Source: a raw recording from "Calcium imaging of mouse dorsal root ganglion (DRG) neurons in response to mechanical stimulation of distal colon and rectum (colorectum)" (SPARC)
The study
The authors remove mouse colorectum with its spinal nerves and T12 to S1 DRGs still attached, keep them in warm Krebs solution, and image the ganglia while stimulating the colorectum mechanically (distension, mucosal shear) and then chemically. The collection was made to characterise which afferents respond to which stimuli and where they lie.

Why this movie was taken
It is one of many such recordings, not chosen for what it shows. It films the T13 ganglion of a 14.5-week male, saline group. VGLUT2 sensory neurons express GCaMP6f (brighter when calcium rises); only a small share of a ganglion's neurons serve the colon. The stimulus, read from the file name, is probably graded distension (steps from 15 to 60 mmHg); onset times are not recorded. Widefield, 172 frames, 0 to 39.9 s (about 0.23 s apart), one in 14 of 2400 kept, so brief events can be missed. Scale unknown. Top: fluorescence, reduced in size. Bottom: same field aligned, each spot's rise over baseline relative to its surroundings (black none, white 4%), lightly smoothed; it hides whole-field changes, and focus shifts, movement or debris can light it up.

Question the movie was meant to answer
Do any cells in this ganglion change their calcium signal during the recording, and if so where and when?

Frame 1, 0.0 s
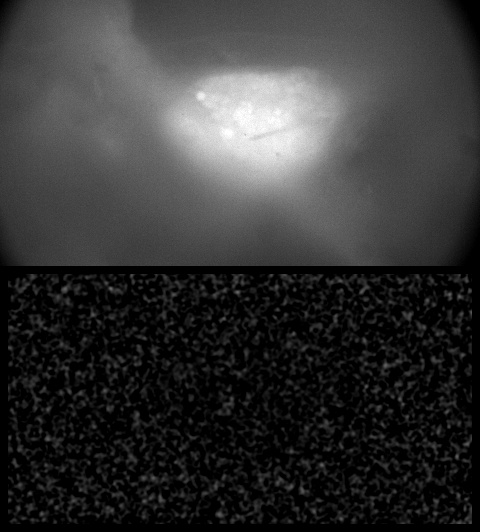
The T13 ganglion holds the cell bodies of sensory neurons whose single axon splits, one branch running to peripheral targets and the other to the spinal cord. Here it is the bright oval mass, with paler bands leaving it that are probably its nerve and root. In the few neurons that serve the colon, stretch of the gut wall opens mechanosensitive channels at the endings. If the ending reaches threshold, action potentials travel up the splanchnic pathway and spinal nerve and invade the soma, where voltage-gated calcium channels open and GCaMP6f brightens. Calcium clears more slowly than the spikes, so a burst should appear as a fast rise and slower decay confined to one cell body. Distension, the probable stimulus, tests which somata do this and at what pressure, although a silent cell may simply innervate another organ.

At this moment the ganglion appears to be at rest. Crowded VGLUT2 neurons give a diffuse glow in which a few round somata stand out, probably through higher indicator expression, higher resting calcium or a shallower position; steady brightness alone does not show firing. The rise map has only fine speckle, slightly weaker within the ganglion than outside it, so no neuron shows a calcium rise above noise.

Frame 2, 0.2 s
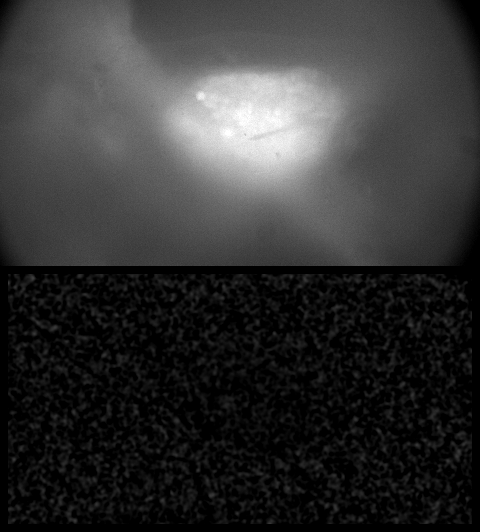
The ganglion's neurons remain quiet: no soma brightens over this quarter second, and the few conspicuous round cell bodies keep their places and their relative brightness. GCaMP6f in a neuron firing a burst would probably have begun to rise within this interval and would still be elevated, because its decay takes longer than the gap between frames. A single spike could still pass unseen: full-rate imaging of mouse DRG somata resolves single spikes (PMC6513768), but here sparse sampling and the glow of out-of-focus neighbours would hide a small rise.

The rise map is fainter than before across the whole field, which is noise rather than calcium, and has no cell-sized spot within the ganglion. The only coherent mark is a weak streak in the tissue beside the ganglion, away from the somata. The ganglion itself has neither moved nor lost focus measurably, so the streak is probably loose tissue shifting or noise. Either distension has not begun, or it has not yet recruited any neuron visible here.

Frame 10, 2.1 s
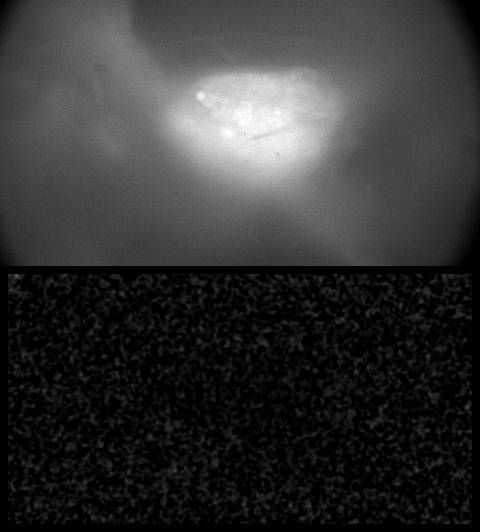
The ganglion's neurons stay at calcium rest for these two seconds: no soma brightens and fades, and the same few bright cell bodies keep their steady glow. The rise map shows only speckle that rearranges from frame to frame, and no cell-sized spot in the ganglion persists as a burst-driven GCaMP6f signal should. The speckle is, if anything, weaker over the ganglion than around it, probably because brighter tissue has less relative noise. A modest rise in a shallow neuron should therefore be detectable, though one deep in the ganglion could be diluted by the glow of its neighbours. The faint streak beside the ganglion has not lasted, as expected of noise or slight tissue movement rather than a loaded neuron.

Silence at rest fits other work: colonic mucosal afferents are generally silent without a stimulus, and some afferents do not respond to mechanical stimuli at all in healthy gut (PMC6288476). It cannot tell whether distension has yet to begin or is still below threshold for the neurons in view.

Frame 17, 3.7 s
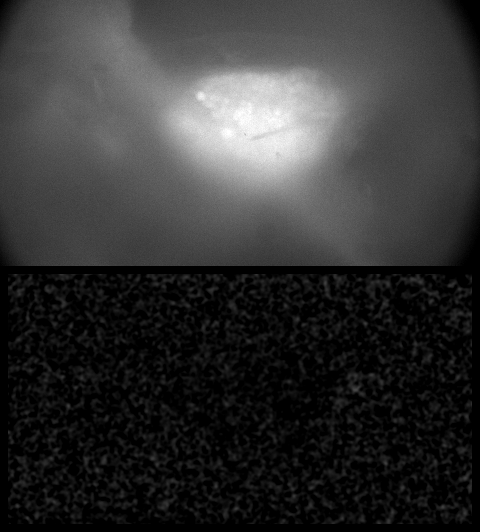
The neurons in view still show no calcium response: the conspicuous somata keep their steady glow, and none has a matching cell-sized spot in the rise map. What is new is a faint, patchy rise at one end of the ganglion, on its blurred margin. It emerges from the speckle at about 3.3 s and is slightly stronger by 3.7 s, so unlike the earlier speckle it lasts across several frames.

This patch is wider than a single soma, has no sharp outline and trails weakly along the ganglion's border, while the ganglion just inside it is unusually dark in the map. A slight displacement or tilt of the tissue would produce that pairing, by carrying bright ganglion over a dimmer edge. Tension passed from the gut along the attached nerve could cause it, but that is a guess. Calcium entry in out-of-focus neurons or axons there remains possible; a fast rise and decay in one fixed, round cell body would favour it.

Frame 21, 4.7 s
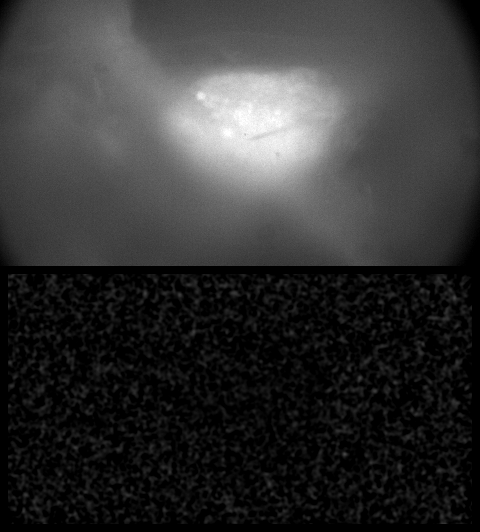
The ganglion returns to its quiet baseline without any neuron having visibly responded. The patchy rise on its margin is weaker by 4.0 s and has merged into the speckle by 4.2 s, so the whole episode lasted under a second, and it never condensed into a round cell body. The conspicuous somata kept their steady glow throughout.

Rise and fall took similar times, whereas calcium in a sensory soma usually climbs quickly and is cleared more slowly by pumps and mitochondria. That fits tissue shifting briefly and settling back better than a burst of spikes, although GCaMP6f can decay within half a second after only a few spikes, so timing alone does not settle it. A brief shift could come from a gut contraction or a pressure change tugging on the attached nerve, but neither is visible here. The patch therefore does not mark distension onset or a recruited afferent.

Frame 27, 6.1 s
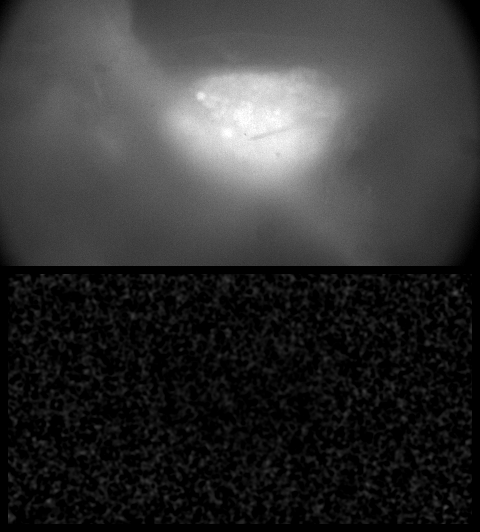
The ganglion's neurons stay at calcium rest from 4.7 to 6.1 s: the conspicuous somata hold their steady glow, and the rise map shows only speckle that rearranges from frame to frame, with no cell-sized spot that persists. The patch on the ganglion's margin has not returned, so it was a single brief episode. That argues against a regularly repeating disturbance with a period of a second or two, but says little about slower gut contractions, which could still tug on the nerve later.

Six seconds without a visible response shows that none of the resolvable neurons is firing strongly enough to load its soma with calcium. If distension is already under way, its pressure is below their threshold or they serve other organs; if it has not begun, this is simply their unstimulated state. The movie cannot yet separate these.

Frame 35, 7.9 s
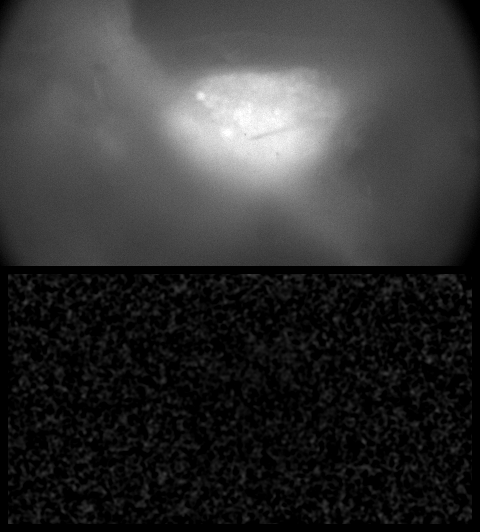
The ganglion may be starting a weak change, but no neuron has clearly fired. From about 6.8 s, a faint, diffuse rise appears inside the ganglion near its upper margin, in the region where somata are better focused. It stays in roughly the same place through 7.2 s and is only just above the speckle by 7.9 s. Unlike the earlier patch, it lies over cell bodies rather than on the blurred edge.

The rise is wider than one of the conspicuous somata and has no round outline, and those somata keep their steady glow. A deeper neuron admitting a little calcium could look like this, because scattering would spread its GCaMP6f signal. A slight local tilt is still possible, but the ganglion neither shifts nor loses fine detail measurably over these frames, so movement is not clearly the better explanation. A sharper, soma-sized rise in the same place would favour calcium entry. For now, no afferent can be called recruited.

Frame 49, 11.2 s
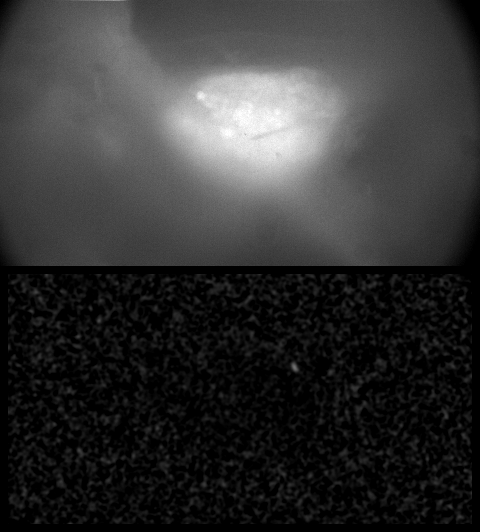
A single neuron may now be admitting calcium, the first localised candidate in this ganglion. At 10.0 s nothing stands out, but by 10.7 s a small spot has emerged inside the ganglion, among the better-focused somata, and at 11.2 s it is stronger in the same place, at nearly 2% over baseline. Glow from neighbouring neurons would dilute the signal, so the true rise in one soma could be much larger. Growth over at least half a second would fit a train of spikes whose calcium accumulates faster than pumps clear it.

The spot is narrow and oblong, about as small as a conspicuous soma or smaller, so it could be part of a cell body. Faint streaks have also appeared at the ganglion margin, so the tissue there is shifting, but the ganglion as a whole stays in place and keeps its focus, which makes a displaced edge less likely. Persistence and a slower decay would favour a neuron. The earlier diffuse rise, slightly nearer the upper margin, lingered to about 9 s and had gone by 10.0 s without sharpening, which weakens the case that it was a cell.

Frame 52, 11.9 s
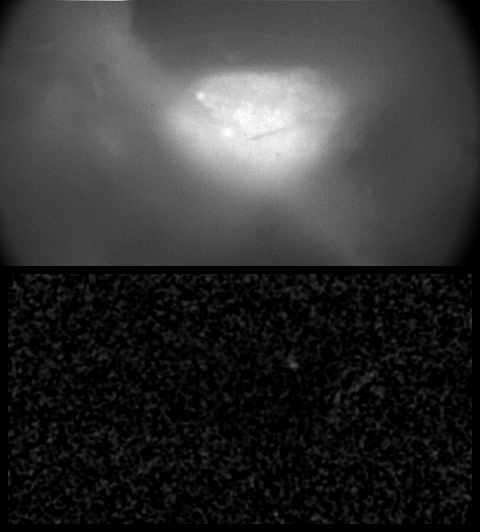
The candidate neuron is losing its signal: its spot peaks at 11.4 s at close to 2% over baseline, dims by 11.7 s and is about two thirds as strong by 11.9 s. Its spiking has probably stopped or slowed, so that pumps and mitochondria now remove calcium faster than channels admit it. With GCaMP6f, a climb of about a second and a fall of this speed would suit a short, weak burst rather than sustained firing.

The spot dims almost exactly where it arose, as one cell body should, and it has lasted over a second, longer than speckle does. The streaks along the ganglion's nearby margin meanwhile strengthen into a curved band that follows the edge, so tissue there is probably shifting or tilting. Because the spot falls while this band grows, and the ganglion as a whole is not measurably displaced, one shared movement does not easily explain both. A repeat at the same place would favour a neuron further.

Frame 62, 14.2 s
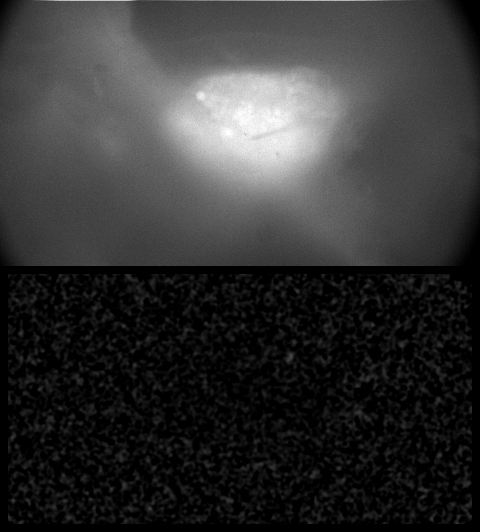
The candidate neuron has a weaker second rise and then rests, while a separate source appears beside it. Its spot drops almost into the speckle by 12.4 s, returns at the same place to a little over 1% above baseline at 12.8 to 13.1 s, and is lost by about 13.5 s. A few more spikes would fit, since leftover calcium alone should only decline, although a rise this small is not far above noise.

From about 12.6 s a fainter rise stands about one soma's width nearer the upper margin, where the diffuse rise lay at 6.8 s. At 14.0 to 14.2 s it is the only one of the two still visible, at about 1%. Two adjacent neurons taking turns would explain this more simply than one source that wanders, and the second could be deeper, since its outline is softer. A tilted edge remains possible for so weak a signal.

The band along the nearby margin has largely dispersed by 13.1 s while the spots persist, which favours local sources over that shift. The other conspicuous somata keep their steady glow, so no wider group of afferents has visibly been recruited.

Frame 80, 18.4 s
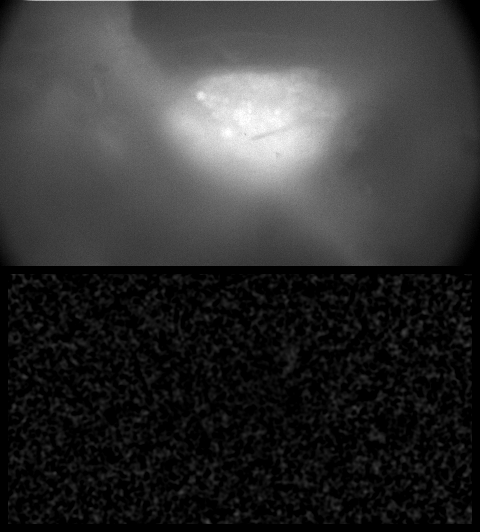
The second weak source, beside the first candidate neuron, rises once more and then settles, while the first candidate stays quiet. Its spot is lost at 14.7 to 14.9 s, returns at its own place at 15.6 and 16.3 s at about 1.2% over baseline, and is near the noise at 17.0 and 17.7 s. Return to one fixed place suggests a real local source rather than random speckle, and a few spikes in one neuron would fit.

The dip needs care, because the ganglion is briefly tugged at 14.7 s and a streak crosses its margin in the same frame. Movement could have hidden the signal for a moment, so the rises on either side may be one longer episode. A gut contraction or a pressure change pulling on the nerve could cause such a tug, but neither is visible.

By 18.4 s a fainter, broader rise covers this site and extends deeper into the ganglion, without a round outline. It could be scattered signal from one or more deeper neurons, or a slight tilt; a single frame cannot decide. The other conspicuous somata remain steady, so no clear distension response has appeared.

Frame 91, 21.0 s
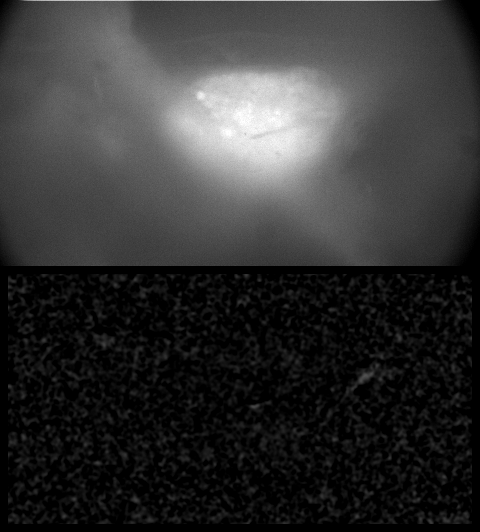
The second weak source may have had another brief calcium rise before the tissue moved. The diffuse rise at its site persists from 18.4 to 19.4 s, condenses into a compact, roughly soma-sized spot at 19.6 s, at about 1% over baseline, and is lost in the speckle by about 20.3 s. Recurrence at one place strengthens the case for a local source, perhaps a few spikes in one neuron. Growth over a second and loss within about half a second, however, is the reverse of the usual fast rise and slow clearance, although a signal this weak can sink into noise quickly. A small tilt remains possible. The first candidate, one soma's width away, stays quiet.

By 21.0 s the site is quiet, and a narrow streak appears on the ganglion's blurred margin. A second one appears along the dark line crossing the ganglion, which is probably a fibre or debris rather than a cell. The whole ganglion is slightly displaced in this frame, so these edges report a tug on the tissue, not calcium entry. It is a stronger version of the tug at 14.7 s, 6.3 s earlier. The conspicuous somata stay steady, so no distension response is evident.

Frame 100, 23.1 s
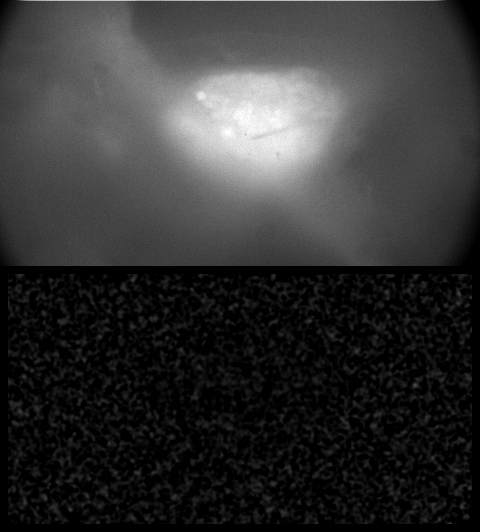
The ganglion settles back to rest, and no neuron shows a calcium rise from 21.5 to 23.1 s. The streaks on the blurred margin and along the dark line both drop sharply by 21.5 s. Only a faint patch flickers at the margin at 21.7 s before it too is lost in the speckle. Their near-simultaneous loss supports a brief shift of the tissue that reversed, since two unrelated edges have no reason to share the calcium dynamics of one cell.

Both weak sources near the upper margin have now been quiet for about three seconds, so any activity there was brief and any calcium admitted has fallen below detection. In other work, afferents differ in how long they fire: pelvic muscular afferents adapt slowly to a held distension, whereas splanchnic ones, whose cell bodies lie at thoracolumbar levels such as T13, adapt faster (PMC6288476). Silence here therefore does not exclude a held stimulus, and without the pressure record it cannot be separated from neurons that serve other organs.

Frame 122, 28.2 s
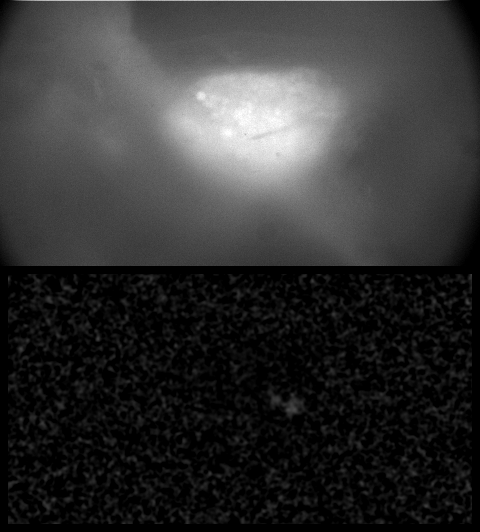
One or two neurons beside the dark line crossing the ganglion have begun to admit calcium, just after the tissue is tugged. From 23.1 to 27.1 s no soma shows a rise that persists. At 27.3 to 27.5 s the whole ganglion is briefly displaced, and streaks light its margin and the dark line's edge. It is the strongest of three such tugs, after those at 14.7 and 21.0 s, so they come about 6.4 s apart. As the streaks vanish a two-lobed rise emerges, and by 28.2 s it stands at roughly 1% over baseline.

Because the rise keeps growing after the ganglion has returned to place, and is patchy rather than a streak along the line, calcium entry explains it better than the movement. Its larger lobe is about as wide as the largest conspicuous soma, with soft edges, as light scattered from an out-of-focus cell body would be. The lobes could be two neighbouring neurons or one blurred cell partly masked by the line.

The timing raises the guess that gut contraction or a pressure change both pulled on the nerve and excited an ending, but the earlier tugs brought no such response. Persistence in place followed by slow decay would strengthen the calcium reading. The conspicuous somata stay steady.

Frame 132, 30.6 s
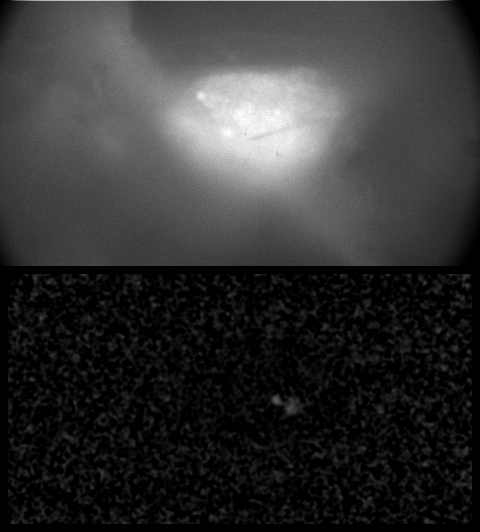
Two neighbouring neurons now look likelier than one blurred cell, because the two lobes beside the dark line change independently. The larger stays in one place, peaks at 28.7 s near 1.5% over baseline, eases by about a quarter by 30.1 s and then holds. The smaller fades into the speckle between 28.7 and 29.2 s, then returns between 30.1 and 30.6 s, more compact and slightly brighter than its neighbour.

The larger lobe's soft outline suits a deeper soma. A quick climb, partial decline and holding phase suggest a burst of spikes followed by slower firing that admits calcium about as fast as the cell clears it, although slow clearance could contribute. The smaller source is sharper, so probably shallower, and its abrupt return would fit a new short burst. No tug of the tissue accompanies that return, and a shift of the dark line does not easily explain one lobe holding while the other vanishes and comes back.

An afferent adapting to a held distension could produce this decline, but spontaneous activity is equally possible without the pressure record. A small spot elsewhere in the ganglion at 30.1 s has gone by 30.6 s, too briefly to call a response.

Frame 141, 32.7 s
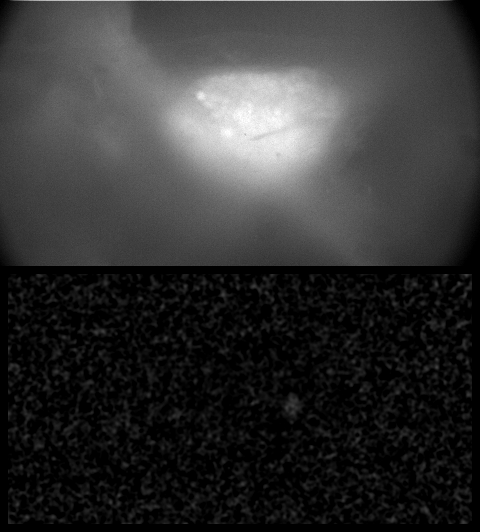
The smaller of the two neighbouring neurons has probably stopped firing and cleared its calcium, while the larger stays loaded. The smaller spot rose within about half a second, stays above 1% over baseline until 31.5 s, then fades in place into the speckle by about 32.2 s. A short spike train lasting about a second would fit: calcium enters quickly, is topped up while spikes continue, and is pumped out once they stop. At this strength the exact shape of the fall is uncertain.

The larger source brightens slightly again to about 31.7 s, near 1.4% over baseline, and looks round at 32.0 to 32.2 s, as a cell body should. By 32.7 s it is dimmer and less regular, so firing may be slowing. Over four seconds in one place suits repeated spiking better than one brief burst. The two separate time courses weaken movement of the dark line as an explanation, but do not show that distension drove either cell.

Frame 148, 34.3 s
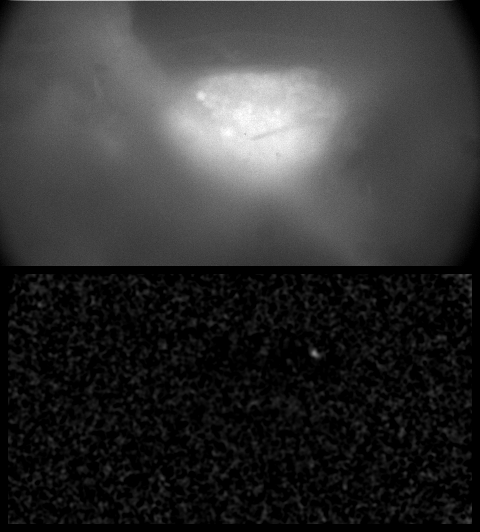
A third neuron has probably begun firing as the larger source beside the dark line clears its calcium. The new spot, near the ganglion's upper margin among better-focused somata, can be made out from about 33 s and climbs in place from 33.6 s to about 2% over baseline by 34.3 s, the strongest local rise so far. Such a climb suits a spike train admitting calcium faster than the soma removes it. Its small size and sharp outline suggest a shallow cell, but it is comma-shaped, so part of a soma or a displaced edge is possible. No displacement of the ganglion accompanies it, favouring calcium entry. It lies more than three spot-widths from both earlier sites near this margin, so it is a different source.

The larger source held near 1% until about 33.4 s, then faded almost into the speckle by 34.3 s, as expected once spiking stops and pumps take over. The two cells' opposite courses argue against one shared shift, but do not reveal whether distension drove either.

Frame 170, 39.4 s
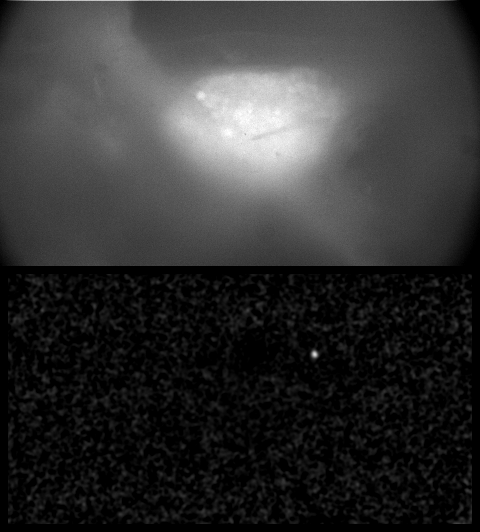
The third neuron stays loaded with calcium for more than five seconds, the clearest and longest local response in this ganglion. Its spot never leaves its place near the upper margin. It pauses near 2% over baseline at 34.1 to 34.8 s, climbs again to about 3.5% by 37 s, and peaks near 3.75% at 39.0 s. GCaMP6f would be expected to fade over that time after one burst, so spikes are probably still admitting calcium at least as fast as pumps and mitochondria remove it; the stepwise climb would fit bouts of faster firing. The comma shape has become a compact, round spot, still narrower than the conspicuous somata, so it is probably a small, shallow cell body. Slow focus drift is unlikely, since neighbouring somata do not brighten with it.

Another small neuron probably fires briefly, well away from the third along the same upper margin. Its spot rises within about half a second, peaks at 37.6 s near 1.6% over baseline and is lost in the speckle by about 38.3 s, with no displacement of the ganglion. A short burst would fit. The larger source beside the dark line also returns weakly, to about 1% at 35.7 to 36.2 s.

Sustained firing would fit an afferent that adapts slowly, though faster adaptation is reported for splanchnic muscular afferents than for pelvic ones (PMC6288476). Without the pressure record spontaneous firing remains possible.

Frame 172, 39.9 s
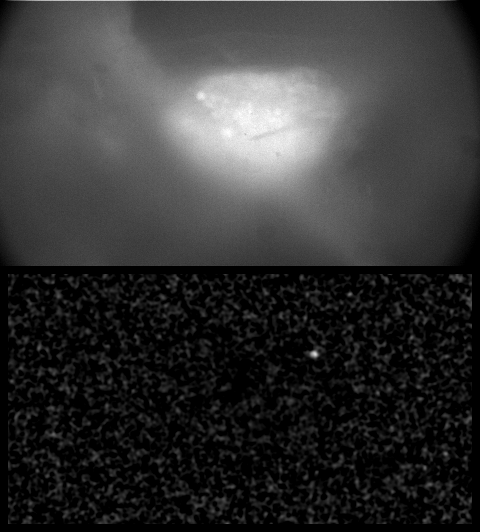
The third neuron is still loaded with calcium when the recording ends, so neither the end of its firing nor its recovery is captured. Its spot stays in place near the upper margin at over 3% above baseline. The slight dimming and lopsided outline at 39.9 s are no guide to clearance, because speckle rises across the whole field in that frame. A faint rise at the larger source beside the dark line is barely above that raised noise, and no other soma joins.

Over 40 s, this ganglion therefore gives one strong, lasting response from about 33 s. Before it came two weaker, probable responses beside the dark line, from about 28 to 34 s, and two weak, adjacent sources near the upper margin: one firing briefly at about 10.5 to 13 s, the other uncertain and flickering until about 20 s. One more cell brightened briefly at 37.6 s. Sparse activity would fit the small share of neurons serving the colon. Their spread in time could reflect distension crossing different thresholds, but that is a guess: without the pressure record, spontaneous firing remains possible, and the third cell's missing decay leaves its adaptation unknown.

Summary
The T13 ganglion houses sensory somata, a few of which serve the colon. Spikes from a peripheral ending can invade the soma and open calcium channels, brightening GCaMP6f until pumps and mitochondria clear the calcium. For the first 10 s no neuron clearly responded; a marginal patch at 3.3 to 4.0 s was probably tissue movement. A small source among the better-focused somata rose from about 10.3 s to nearly 2% at 11.4 s and again, weakly, at 13.1 s. A second, softer source one soma's width away flickered at about 1% until 20 s. Brief tugs displaced the ganglion at 14.7, 21.0 and 27.5 s. Just after the last, two sources appeared beside the dark line. The larger peaked near 1.5% at 28.7 s, held about 1% until 33.4 s, then faded; the smaller returned at 30.6 s and was lost by about 32.2 s. They are probably neighbouring neurons. From about 33 s a third neuron, nearer the upper margin, climbed above 3% and stayed loaded to the end at 39.9 s, probably through continued spiking. Another cell along that margin brightened briefly at 37.6 s. The most conspicuous somata stayed steady throughout.

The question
Yes: several cells probably change their calcium signal, one beyond reasonable doubt. The strongest is the soma near the upper margin, rising from about 33 s and still bright at 39.9 s. The larger source beside the dark line (27.8 to about 34 s) and the early source at 11.4 s are also probably neurons: in a second recording of this ganglion, taken during mucosal shear, signals rise again at these three places. The smaller source (30.6 s) and the brief spot at 37.6 s are probable; the softer early source (14.2 s) remains uncertain. At 0.0 and 6.1 s no response rises above noise. Brief or deep responses may be missed, and without a pressure record none can be tied to distension.

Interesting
1. The third neuron climbed in steps over about 4 s and did not recover before the end. In the shear recording the same spot rose for about 8 s and then cleared within about 3 s, so it is a real cell that can recover. Activity under both stimuli could mean spontaneous firing or sensitivity to both, but mouse afferents responding to both distension and mucosal contact are reported only in the pelvic pathway (PMC6288476), while T13 is splanchnic. Spontaneous firing is therefore a serious rival. I am confident in the rise but not its cause. Recordings with logged pressure, unstimulated controls and silencing of the colonic nerve would separate these.

2. The two sources beside the dark line were adjacent but followed different time courses, so they are probably independent afferents. Coupling through satellite glia is less likely: in mouse DRG, dye passed from neurons to glia around neighbouring neurons in 0% of cases at 3 months, about this animal's age, and never directly between neurons (PMC9916822). Full-rate confocal imaging with a gap-junction blocker would test it.

3. The tugs at 14.7, 21.0 and 27.5 s are 6.3 to 6.5 s apart and grow in size. They could be gut contractions or the start of pressure steps, which lasted 5 s each in a similar preparation (PMC6513768). Only the last was followed at once by clear calcium rises, so a threshold crossed at that moment is possible, but confidence is low. Logged pressure and a view of the gut would decide.

